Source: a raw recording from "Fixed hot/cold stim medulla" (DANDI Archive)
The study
Live larval zebrafish are imaged by two-photon microscopy while the water flowing past them is warmed and cooled, to ask how neurons of the medulla represent hot and cold. Planes through the hindbrain were recorded one after another, each in its own run of the same sequence.

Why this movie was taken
It is one of many such runs, not chosen for its content and possibly uneventful. Fish 73, 6 days old, nac -/-; Elavl3-H2B:GCaMP6s; plane index 0, aimed at the medulla; neighbouring regions may be included. One grey panel: each small spot is a neuronal nucleus, brighter when its neuron is active. 0-1068 s, 171 frames, each a 6.3 s average, so faster changes are blurred. Pixels 0.893 µm (field about 400 µm). Lightly smoothed, fixed contrast, gamma 0.75; no motion or bleaching correction; the focal plane may drift, fine speckle is noise, and the image may be rotated or mirrored. Approximate °C: 24.5 to 34 s; 19.9 by 82; 24.2 by 110; 28.6 by 167; 32.2 by 225; near 31.4 to 311; 20.5 by 412; 18.7 by 500; 24.4 by 553; 30.7 by 667; near 31 to 734; 25.8 by 818; 24.4 by 877; 19.9 by 930; near 19.3 to 973; 27.1 by 1016; 25.6 by 1055; 27.6 at 1068.

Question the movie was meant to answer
Does the brightness of any nuclei change with water temperature, and if so where and when?

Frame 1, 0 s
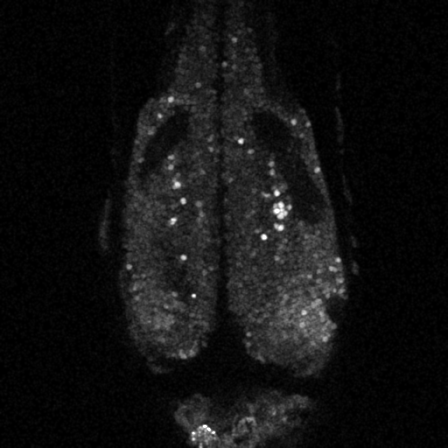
The hindbrain of a 6-day-old zebrafish is at baseline here, in water near 24.5 °C, before the first cooling. Nearly every neuron carries GCaMP6s tethered to histone H2B. Firing admits calcium, which spreads into the nucleus and brightens the sensor, with a slow decay over seconds, so sustained activity should register better than brief bursts.

The two halves of the medulla flank a dark midline and narrow at one end, probably toward the spinal cord. Dark lateral areas poor in nuclei are probably neuropil, where axons and dendrites meet. The tissue across the gap at the broad end is probably more rostral, but I cannot identify it from this plane.

In larval zebrafish, trigeminal and other somatosensory neurons detect skin temperature and send it to the hindbrain, where known cell types follow heating, cooling or the rate of change. Those circuits help shape swimming and turning. The coming ramps, repeated in both directions, test for such cells here.

Most nuclei are dim. A few on each side form a loose lengthwise column, with a tight bright cluster on one side only. That asymmetry could reflect activity, sensor expression or a tilted plane; one frame cannot separate these, or link any cell to temperature.

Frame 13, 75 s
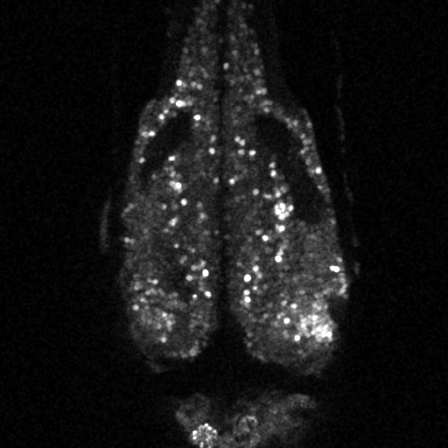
Cooling is under way, and neurons on both sides of the medulla have fired in two separated waves. The first comes in the average that spans 31-38 s, as the ramp is only beginning: the tissue jolts lengthwise and nuclei brighten along the lateral margins, in the columns and at the narrow end. Most dim by 50 s, then a larger population lights up at 75 s, near 20-21 °C, including matched groups beside the midline near the broad end.

The water had barely cooled at the first wave, and it came with a shift of the tissue, so it probably reflects a bout of swimming or struggling rather than cold. Tail movement is not recorded here.

Better candidates for cold-related firing stay on or build: one paramedian nucleus and a pair at the opposite lateral margin remain bright from 38 s. A lateral cluster at the broad end, on the same side as the tight bright cluster, climbs steadily from 38 s to 75 s, with a weaker rise across the midline. Neurons there also flickered at 13 s, so spontaneous firing remains possible. Members of the tight cluster had faded by 25 s and relit with the first wave, which links them to that event more than to cold.

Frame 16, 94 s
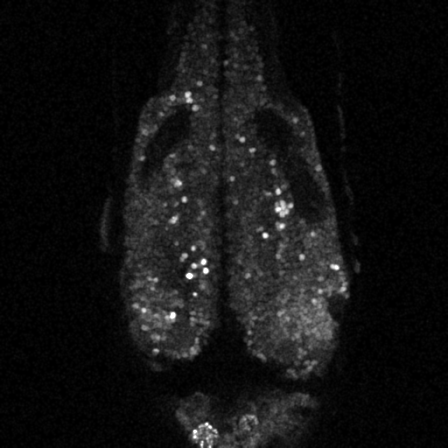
Cooling ended near 82 s, and as the water rewarms the second wave of firing dies away across most of the medulla. Nuclei toward the narrow end and along the margins dim over about 12-18 s, as expected if firing stopped and the sensor decayed slowly. The one-sided lateral cluster at the broad end is fading by 88 s and largely dim at 94 s. That fits neurons driven by cold or cooling, but also decay after a shared movement-related burst; the later coolings can separate these.

The matched paramedian groups have split. Neurons on the side opposite the tight bright cluster keep firing, with additional members brightening from 82 s, while their counterparts fade. Temperature alone does not readily explain this asymmetry. In other work, hindbrain circuits for turning and eye position hold one-sided activity for seconds, so that is a plausible guess.

The lateral pair stays bright into warming, weakening it as a cold candidate, although sensor lag still allows it.

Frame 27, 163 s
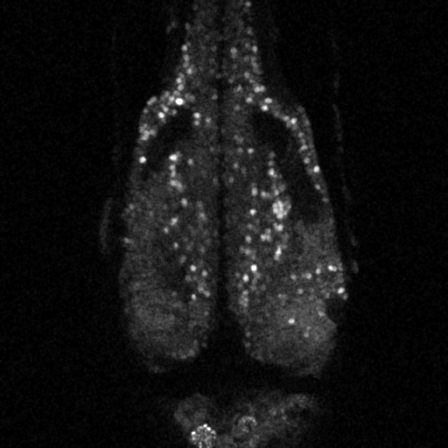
Two shared bursts cross the medulla around the start and end of a warming ramp, after a quiet spell with the water held near 24.3 °C. The one-sided paramedian group had mostly dimmed by 107 s, and little fired at 119-126 s. At 138 s, as warming begins, the tissue smears lengthwise, so the fish probably moved, and nuclei along both lateral margins brighten; by 145 s the margins, columns and narrow end all fire. They fade by 151-157 s and fire again at 163 s, near 28 °C, with the paramedian neurons on both sides.

Margins, columns and narrow end also fired during cooling, so these neurons probably follow movement or arousal, which either thermal change might trigger, rather than cold.

The lateral cluster at the broad end behaves differently: it stays dim through both bursts, strengthening it as a cold or cooling candidate. The marginal pair on that same side dims by 107 s and is bright again during warming, with neighbours joining from 151 s. That argues against cold specificity and could reflect heating or the shared bursts.

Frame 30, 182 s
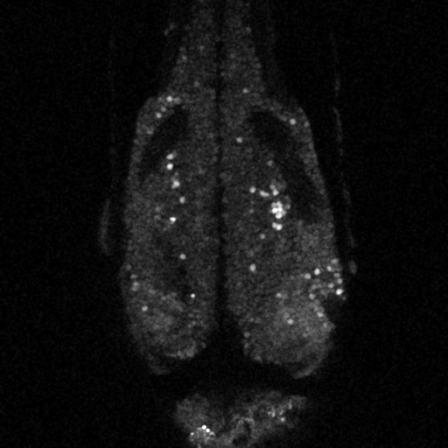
The shared burst ends by 170 s, just as the water levels off near 28.7 °C, leaving a smaller set of active neurons. The narrow end and most of the margins and paramedian columns go dim within about 6 s. A readout of absolute temperature would not shut off in water that stays warm. Drive by warming rate could stop here, but the earlier burst in this ramp also died while warming continued, so a brief movement or arousal signal fits better.

The lateral group along the margin at the broad end, on the same side as the tight bright cluster, outlasts the burst and has more distinct bright nuclei by 182 s. That makes it the best heating candidate so far, although its original pair also fired during cooling, so members may differ. The cold-candidate cluster lies beside it on the same side and stays mostly dim, so heating and cooling candidates seem to be neighbours. Across the midline, a few lateral nuclei brighten weakly from 176 s.

The tight cluster and several column neurons stay bright. Cluster members rose after each burst, so their persistence says little about heat.

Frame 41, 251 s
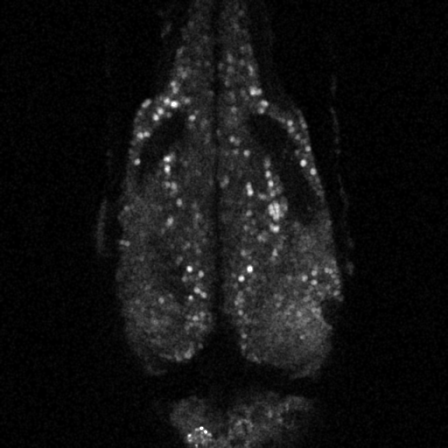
Two kinds of activity now separate in the hot medulla. The shared burst recurs at least three times, at 195, 214 and 251 s, recruiting the margins, narrow end and paramedian columns on both sides, with near-quiet between. The tissue smears lengthwise each time, most at 195 s, so these are probably movement bouts, perhaps promoted by heat. They also come while the water is level, at 195 and 251 s, so warming is not required.

Between bursts, the lateral heating candidates at the broad end build up instead, with more and brighter nuclei at 207, 226 and especially 239 s. Water peaked near 225 s, so their persistence favors a response to sustained warmth over one to warming rate, although sensor lag could contribute. A smaller group across the midline brightens weakly too, suggesting a bilateral heat response. Most of the cold-candidate cluster, which lies beside the stronger group, stays dim, which supports separate cells. One or two neurons in each lateral margin, next to the dark areas, also stay raised between bursts.

The lateral groups look dimmer during bursts, then return. A brief focal shift could explain this, since the steady tight cluster also blurs; suppression during movement is possible.

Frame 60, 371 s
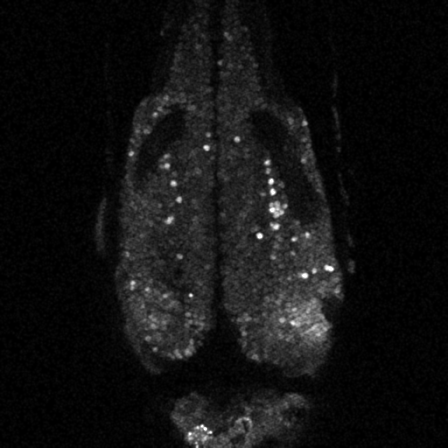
Cooling now tests the heating candidates, and they split. In the hot water they stay active at 270 and 289 s, but as it cools from 31 to about 25 °C several dim by 352-371 s, as heat-driven neurons should. A marginal pair and one more medial neuron stay bright. Sensor decay over seconds probably cannot explain such persistence, so these three are not simple heat reporters.

The shared burst returns weakly at 289 s and strongly at 314 s, about when cooling begins, then is absent at 333, 352 and 371 s. Falling temperature alone therefore does not sustain it, consistent with intermittent movement or arousal.

Several neurons brighten during cooling instead: one medial to the tight cluster and one lateral to it from 333 s, a near-midline pair, clearest at 371 s, and a few on the opposite lateral margin. These are cooling candidates, though the medial one was active at 270 s. The diffuse glow at the broad end could be out-of-focus activity or a focal shift.

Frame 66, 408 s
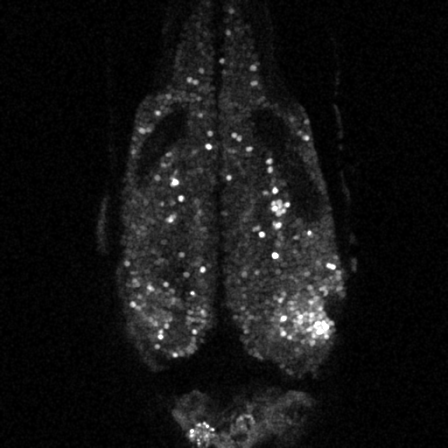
Cooling now recruits a large lateral population at the broad end, on the same side as the tight cluster. Its rise is already under way near 25 °C at 371 s, seen first as a diffuse glow that resolves into distinct nuclei by 390 s; these brighten and multiply through 408 s, near 21 °C. A smaller group on the opposite side brightens too, suggesting a bilateral cold or cooling response. The gradual build-up differs from the shared bursts. The tight cluster also sharpens, so a focal shift may reveal some nuclei.

The first cooling favored the same side and followed the same gradual course, so this is a repeat. The dominance of one side may still reflect a tilted plane. Holding cold will help separate temperature from cooling rate.

One neuron in the column beyond the tight cluster switches on at 383-390 s and stays bright, adding a candidate. The persistent medial neuron near the marginal pair fades by 390 s, so my rejection of it as heat-driven was premature; the pair persists. Scattered narrow-end neurons brighten by 402-408 s, perhaps with movement or arousal.

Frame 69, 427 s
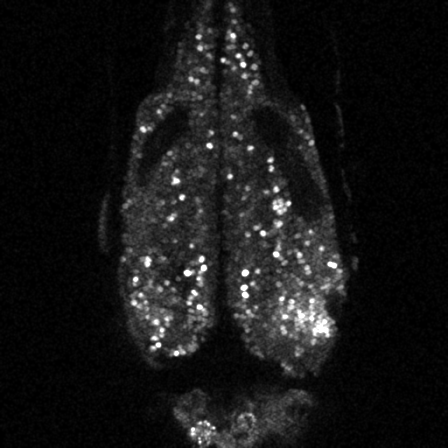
Two populations now respond in sequence near 20.5 °C. Matched paramedian neurons on both sides, near the broad end, switch on by 415 s and stay bright as more join through 427 s. The narrow end remains mostly quiet until 427 s, when many neurons light up on both sides, together with scattered lateral neurons. The margins hardly change, and many of these narrow-end cells barely fired in the hot bursts, so this is not the same event repeated. It could be a cold-favored kind of movement or arousal, or cold drive to a separate set of cells.

The paramedian neurons lead it by about 12 s, so they are not simply part of it. Matched paramedian groups also fired near 20-21 °C in the first cooling, which makes them cold candidates. However, paramedian columns also joined hot bursts, so preparation for movement is an alternative.

The large lateral population stays bright, and its smaller counterpart across the midline strengthens, although cooling slowed sharply near 412 s. This leans toward a response to cold itself over cooling rate, but sensor decay makes 15 s too short to decide.

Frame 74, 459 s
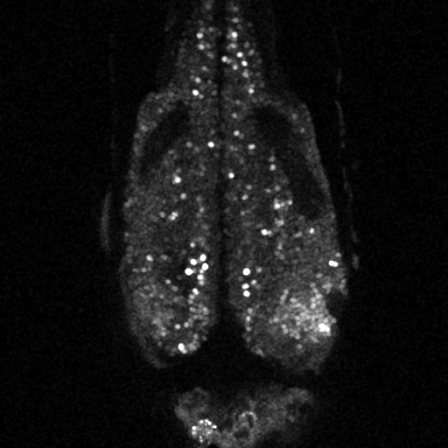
The two cold-responsive populations now separate while the water cools slowly from about 20 to 19.5 °C. The paramedian neurons on both sides keep firing throughout, and another joins by 446 s on the side opposite the tight cluster. The narrow end falls by about half after 427 s, stays well above its resting level, and peaks again at 459 s without matching changes in the paramedian neurons. Its firing therefore has a sustained part in the cold with bursts on top, and the paramedian response does not depend on those bursts; a self-sustaining state remains possible.

The lateral population weakens instead. Its smaller counterpart loses about half its signal by 446 s, and the larger group, strong until 440 s, drops by about a third by 459 s. Because the water is still getting slightly colder, absolute cold alone does not set its level: cooling rate or adaptation probably contributes. The tight cluster dims too, so a focal shift may contribute.

The column neuron recruited at 383-390 s also fades by 446-452 s, whereas the marginal pair persists. A pair at the broad end's edge, opposite the tight cluster, brightens by 440 s and stays on, another cold candidate.

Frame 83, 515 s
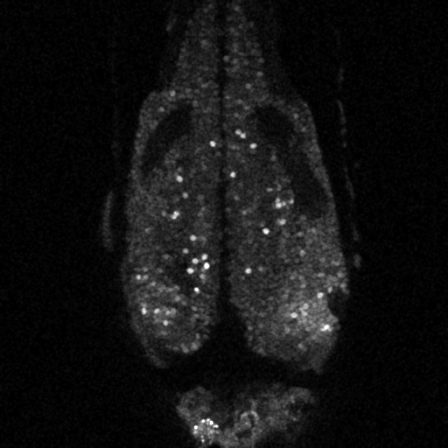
Rewarming from about 500 s gives the paramedian neurons their clearest test yet, and they pass on one side. Opposite the tight cluster, a core group stays bright through 503 s, then dims clearly by 515 s, near 20 °C. Nuclei in the tight cluster and near the midline stay sharp, so focal drift alone is unlikely. These neurons probably follow cold and shut off with warming. Their counterparts across the midline fall to one bright cell by 477 s, while the water is still cooling, so adaptation or another drive shapes them.

The large lateral population regains distinct bright nuclei at 490-496 s and fades by 515 s, so my cooling-rate reading is too simple; cold drive with adaptation or intermittent firing also fits. The pair at the broad end's edge fades by 477 s, which weakens it as a cold candidate.

The narrow end stays active through the cold, peaks at 490 s, then declines from 503 s and is quiet by 515 s. Its shut-off with rewarming suggests cold supports this firing, not only separate bouts. Opposite the tight cluster, several lateral neurons brighten from 503 s, possible warming candidates.

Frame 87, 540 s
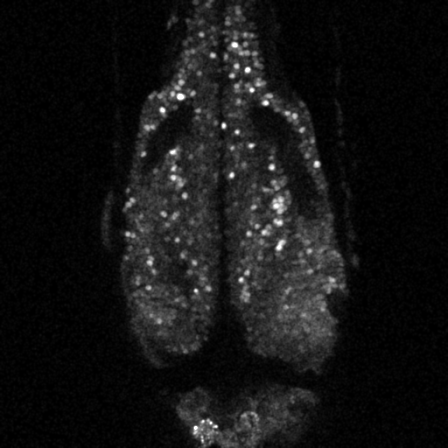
The paramedian core opposite the tight cluster completes its shut-off as water rewarms from about 20 to 22 °C. Its nuclei are dimmed but still distinct at 515 s, fall steeply by 521 s and have nearly all faded by 528 s. One neighbour toward the narrow end does the reverse, peaking at 521-528 s before dimming; it also flashed at 107 s, as the core faded after the first cooling.

A shared burst then follows. The tissue smears at 534 s, probably as the fish moves, while the narrow end brightens; by 540 s, near 23 °C, both margins, both lengthwise columns and neurons around the tight cluster are bright. The core is scarcely re-engaged, whereas paramedian neurons across the midline are, which supports cold drive for the core and a movement or arousal contribution for its counterparts.

The lateral warming candidates fade from 528 s as warming continues, weakening that label. The large lateral population shrinks to a few bright cells by 521-528 s, then dims. Its decline precedes the smear, so burst-related suppression or displacement cannot explain all of it; loss of cold drive would.

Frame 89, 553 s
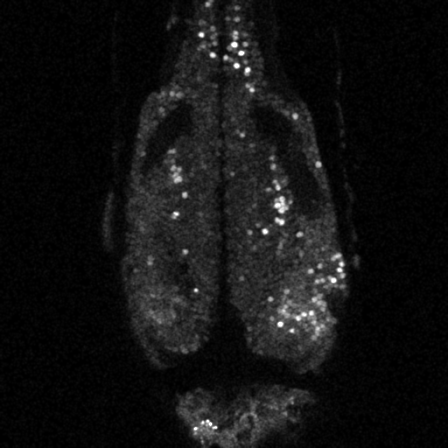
The shared burst collapses as the water warms to about 24.4 °C, and lateral neurons at the broad end take over. The margins and paramedian columns dim sharply by 547 s, as expected when brief movement or arousal ends. A compact group at the narrow end stays bright on both sides through 553 s, however, so some neurons there probably receive longer-lasting drive.

The lateral activity shifts sides. Opposite the tight cluster, several neurons brighten at 547 s and fade by 553 s. On the cluster's side, neurons near the margin brighten at 547 s, then many more medial and rostral ones by 553 s. The tight cluster is already sharp at 547 s, so refocusing alone is an unlikely explanation.

This region also fired during cooling, so its population as a whole is not cold-specific. Intermixed warm and cold cells, or rebound after the burst, could explain the return. The paramedian cold core stays mostly dim, consistent with its shut-off on warming.

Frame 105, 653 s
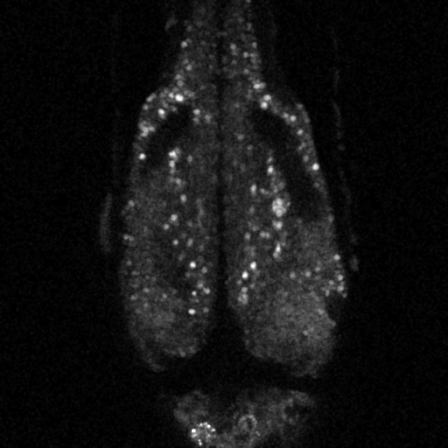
The medulla is mostly quiet while the water is held near 24.8 °C, yet a shared burst comes anyway. The narrow-end group and most of the large lateral population are dim by 572 s, so the latter's surge was transient and looks more like rebound or intermittent firing than a readout of temperature. At 616 s, with the water steady, both margins, the columns and some paramedian neurons fire together and fade within about 12 s. Such bursts therefore need no thermal change.

Lateral neurons opposite the tight cluster flicker at 603 s, before any warming. Along the margin on the cluster's own side they brighten at 635-647 s, as a ramp carries the water from about 25.5 to 27.5 °C; only this increase fits heat drive, as in the first warming.

At 653 s, near 28.5 °C, both margins, the columns, the narrow end and the paramedian groups fire while nuclei look stretched lengthwise, probably a movement bout. Most of the broad-end lateral population stays dim, consistent with suppression, though motion could blur it.

Paramedian neurons of the cold core, opposite the tight cluster, join this hot burst for about one frame. Cold is therefore not their only drive; a brief movement or arousal input probably adds to it.

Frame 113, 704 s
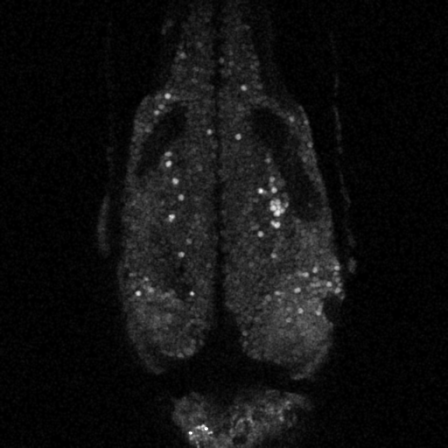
The lateral populations at the broad end fire again in hot water, repeating their behavior in the first heating. As the burst dies by 660 s, nuclei on the tight cluster's side brighten, more strongly by 672 s. More join by 685 s, along with a smaller group across the midline. Both groups remain active at 704 s, though many members are dimmer, while water holds near 31 °C. Persistence on this plateau supports sustained heat over warming rate, with some adaptation or intermittent firing. Because this region also fired during cooling, heat and cold cells may be intermixed.

A second shared burst at 678 s recruits the margins, narrow end and paramedian columns, then largely ends by 685 s without a matching temperature change, so heat may promote such bouts but does not time them. The lateral group weakens then rebounds, consistent with suppression, although the tight cluster also blurs.

Paramedian neurons around the cold core fade by 660 s and rejoin weakly at 678 s. Their hot-water firing is therefore burst-linked, unlike the prolonged activity in cold.

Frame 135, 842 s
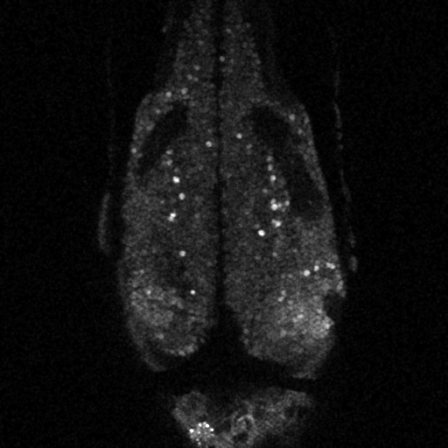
As the water cools from 31 to about 25 °C, the lateral population opposes any single temperature label. Shared bursts come at 710-716 s in steady hot water and at 741-748 s as cooling starts, each with lengthwise smear, so they again look like movement. Between them the smaller lateral group opposite the tight cluster surges at 729 s and is fading by 748 s; the larger group shrinks to a few bright cells by 773 s, near 28-29 °C, as heat-driven neurons should. Yet neurons along its edge brighten again at 798 s and spread medially by 817 s, at 27-26 °C, close to where the slow rise also began in the previous cooling. Most fade by 842 s, when cooling has slowed, which fits a cooling-rate contribution, though intermittent firing is as likely. A few occupy positions also active at 704 s, so not every cell is purely heat- or cold-driven.

The tight cluster progressively loses bright members from 773 s while nearby column neurons stay sharp. Its members had risen after each burst, and none follows 741-748 s, so slow decay after movement explains this at least as well as falling temperature. One neuron just medial to it, toward the broad end, brightens instead, a cooling candidate. The paramedian cold core stays mostly quiet, as expected above about 21 °C.

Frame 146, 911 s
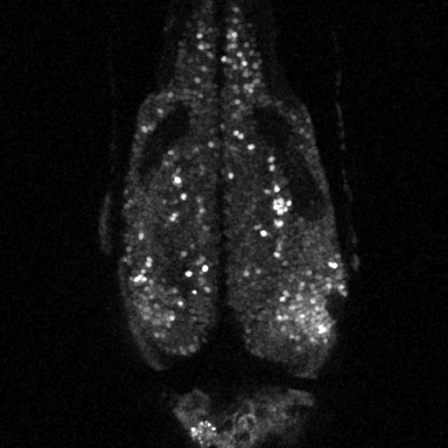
The third cooling again recruits the lateral populations and paramedian cold core, after a burst near 25 °C. At 854 s the tissue smears while the margins and paramedian neurons on the tight cluster's side fire, probably a movement bout. By 867 s the paramedian neurons are quiet, while the narrow end and lateral neurons opposite the cluster are bright, consistent with rebound. The narrow end is dim by 880 s.

As cooling proceeds from 877 s, the lateral population on the cluster's side builds from 886 to 911 s, reaching about 21.5 °C, much as in the second cooling. Its counterpart strengthens too. This repetition supports a contribution from cooling, although not an exclusive one.

Several core neurons switch on by 911 s, with few counterparts across the midline. The narrow end fires simultaneously, so persistence must separate cold from another bout.

The tight cluster regains its members by 861-867 s, before cooling and just after the smear. Neighbouring nuclei and the surrounding tissue look much the same before and after, so a focal shift is unlikely to be the whole cause. Activity triggered by the bout and outlasting it fits better, and heat preference does not.

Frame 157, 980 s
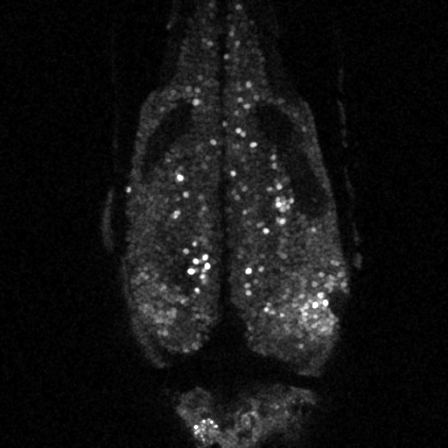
The paramedian cold core now gives its clearest repeat. More core neurons switch on by 924 s, joined by three bright counterparts across the midline, near 20 °C as in the second cooling. Both groups hold through 967 s at about 19.3 °C. The narrow end, strongest at 942 s, falls by more than half by 955 s, so a bout alone does not explain their firing; sustained cold drive, perhaps with recurrent excitation, probably does. The counterparts weaken by 980 s, just after rewarming begins, while the core stays bright, matching its slower shut-off last time. Their persistence corrects my suggestion that the counterparts are mainly movement- or arousal-linked.

The lateral population on the tight cluster's side peaks around 917-929 s, then loses only about a fifth of its signal during the cold hold, and its smaller counterpart also weakens. Firing that largely lasts while the water is level argues for drive by cold itself with partial adaptation, more than for cooling rate, though the tight cluster dims too, so a focal shift may contribute. The column neuron toward the broad end also fades by 980 s, as before. The marginal pair, bright at 955 s, declines through 967-980 s.

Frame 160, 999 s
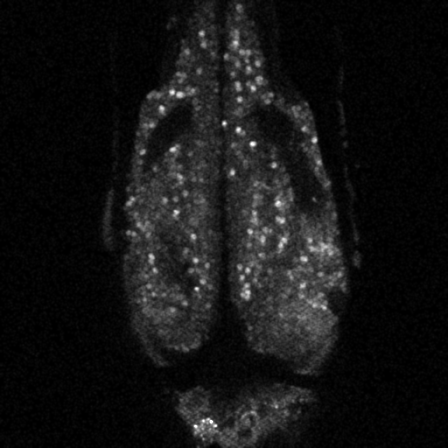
The paramedian cold core shuts off as water warms rapidly, repeating its behaviour after the second cooling. Its neurons, still bright at 980 s, weaken at 986 s and are mostly faint by 993 s, near 22 °C; the remaining counterparts across the midline fade by 986 s. One neighbour toward the narrow end lights up at 993 s as the core fades, again as before, so a focal shift cannot explain everything, although the tight cluster also dims. Loss of cold drive, with sensor lag, probably accounts for the decline.

A shared burst follows at 999 s, recruiting the narrow end, margins and columns, probably with movement, since the tissue smears. Paramedian neurons on the tight cluster's side fire strongly, while the core is only weakly active. The counterparts' region therefore seems to combine cold and burst drive, whether in the same or neighbouring cells.

The broad-end lateral population thins before the burst, so suppression by it cannot explain this decline; like the core, it fades with rewarming, as after both earlier coolings. Opposite, a few lateral neurons brighten briefly at 986 s, modestly reviving the warming-onset candidates.

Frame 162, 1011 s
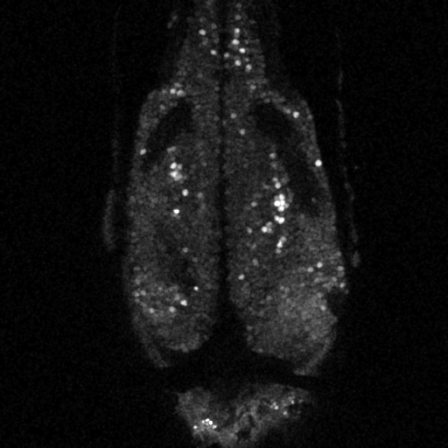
The shared burst winds down over about 12 s while the water keeps warming, from roughly 24 to 26 °C. At 1005 s the margins and the paramedian neurons on the tight cluster's side still fire; by 1011 s both have dimmed to isolated nuclei. A compact group at the narrow end stays bright on both sides, as after the burst at 540 s, so some neurons there probably receive longer-lasting drive after such events.

Opposite the tight cluster, lateral neurons at the broad end switch on only at 1011 s, as the burst fades. A similar delay followed the bursts at 540 and 854 s, making post-burst rebound at least as plausible as a warming response. The large lateral population across the midline stays mostly dim, and the cold core remains largely silent.

The tight cluster brightens and a compact column group appears opposite it, so the cluster's one-sidedness is not fixed. Refocusing after movement could contribute to both.

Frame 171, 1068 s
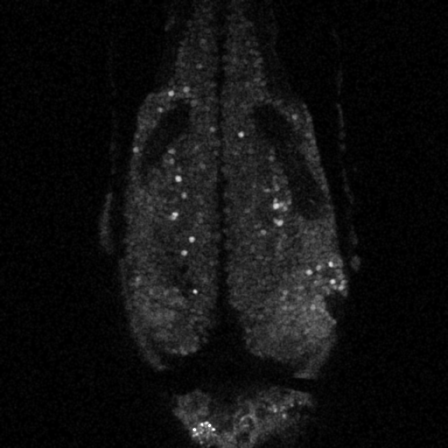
The medulla settles after the last burst, during a small reversal from about 27 to 25.6 °C and back to 27.6 °C. Lateral neurons opposite the tight cluster are dim by 1018 s, although the water has barely changed, which favors post-burst rebound over warming drive. The narrow end fades by 1030 s, and the cold core stays silent, consistent with needing much colder water.

On the tight cluster's side, broad-end lateral neurons flicker at 1030 s, then brighten in larger numbers at 1049-1055 s as cooling ends. By 1068 s the medial ones fade while those at the margin stay bright. Spontaneous firing could explain this as well as cooling.

The neuron medial to the tight cluster is brightest at 1043-1055 s and dims on rewarming, again like a cooling cell, but the cluster dims too, so focal drift may contribute. A neuron beside the core, toward the narrow end, brightens at 1061-1068 s as rewarming begins, without any core activity to end first, which favors a warming response. Overall, the paramedian cold core is the most sharply temperature-linked population. The large lateral population on the tight cluster's side also fired in all three coolings and faded on each rewarming; a smaller set near it, active in heat, is less certain.

